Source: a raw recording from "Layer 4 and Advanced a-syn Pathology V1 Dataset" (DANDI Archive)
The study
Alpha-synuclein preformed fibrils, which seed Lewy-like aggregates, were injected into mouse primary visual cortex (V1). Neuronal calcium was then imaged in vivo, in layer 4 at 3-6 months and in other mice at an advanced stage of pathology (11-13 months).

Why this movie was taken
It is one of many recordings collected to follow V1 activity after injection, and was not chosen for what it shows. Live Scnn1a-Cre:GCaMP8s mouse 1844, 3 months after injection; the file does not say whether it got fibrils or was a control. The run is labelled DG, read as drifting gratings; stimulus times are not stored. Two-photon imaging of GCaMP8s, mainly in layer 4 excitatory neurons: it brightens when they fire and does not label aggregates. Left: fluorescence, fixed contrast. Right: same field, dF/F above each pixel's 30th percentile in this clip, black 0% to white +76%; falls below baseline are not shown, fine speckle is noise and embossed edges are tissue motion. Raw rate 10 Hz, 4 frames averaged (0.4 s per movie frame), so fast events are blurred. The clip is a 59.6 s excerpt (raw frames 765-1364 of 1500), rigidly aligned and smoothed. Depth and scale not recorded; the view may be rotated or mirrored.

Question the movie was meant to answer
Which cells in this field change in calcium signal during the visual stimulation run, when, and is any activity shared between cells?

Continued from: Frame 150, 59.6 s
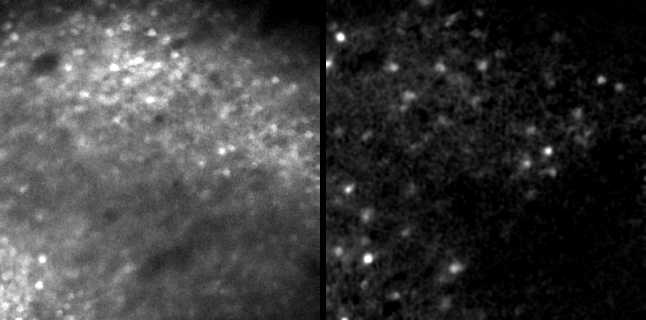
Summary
In this patch of mouse V1, mainly layer 4 neurons are expected to combine thalamic drive, local excitation and inhibition; GCaMP8s reports their spiking through calcium entry. Most labelled cells stayed near baseline while small, changing subsets fired, typically about 10 of 144 detectable sources at once. A paired source at the band's edge and a soma at its far edge were active at 0.0 s. Scattered cells fired together around 7.2 and 15.2 s, and the smaller group led the main band at 18.0–19.2 s. The far-edge neuron had strong bouts at 23.2–24.8, 26.8–29.6 and 46.4–49.2 s. The smaller group dominated near 35.2 s, both populations fired within about a second at 46.4–47.6 s, the main band dominated at 55.2 s, and another selective, widespread recruitment ended the clip at 59.6 s. Between these episodes the whole field dipped by about 10–20%. Active cells mostly decayed through the dips and few new ones started, so these are probably pauses in population firing, though a few cells fired through them.

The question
Partly. The movie shows which cells change and when: the far-edge neuron (0.0, 24.8 and 49.2 s), a soma on the band's soma-poor edge and an elongated source (15.2 s), soma-poor-zone sources (24.8 s), smaller-group cells (15.2, 49.2 and 59.6 s), and scattered band cells (15.2 and 59.6 s). Activity is partly shared: separate cells rise within about a second of each other near 15.2, 47, 54–55 and 59.6 s, but most neighbours do not join and decay times differ. Motion makes weak coincidences unreliable. Without stimulus times, grating responses cannot be established, nor can a fibril effect with treatment unknown.

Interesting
1. Onsets cluster on a 4.0 s cycle, more than independently shifted cell traces would, and deep dips recur about every 8 s (10.0, 18.4, 26.0, 34.0, 42.0 and 50.4 s, then a shallow one at 58.8 s). A 4 s component also appears in recordings from two other mice, which points to trial pacing. The dips scale with local brightness, unlike stray light, and the soma pattern stays in place, unlike a focus shift. Visually driven neuropil in mouse V1 is strong and coherent over at least 200 µm in layer 2/3 [PMC5519560], so paused visual drive could produce them. Confidence: high in the timing, moderate in the cause; brightness changes could contribute. Test: align to stimulus logs, pupil, running and a blank-screen run.

2. The far-edge neuron's strong onsets at 23.2 and 46.4 s are 23.2 s apart, perhaps a repeated preferred grating; its restart at 26.4 s could be a related direction. Confidence: high that the same cell recurs, low for tuning. Test: trial-averaged tuning across the full run.

3. Smaller-group cells start during two pauses (18.0 and 34.4 s), with haze rising locally around them, yet across the clip the group and band neither alternate nor fire together more than chance. Different retinotopic input, depth or local excitation could let the group start early. Confidence: high in the early starts, low in the cause. Test: neuropil-corrected correlations, receptive-field mapping and a depth stack.

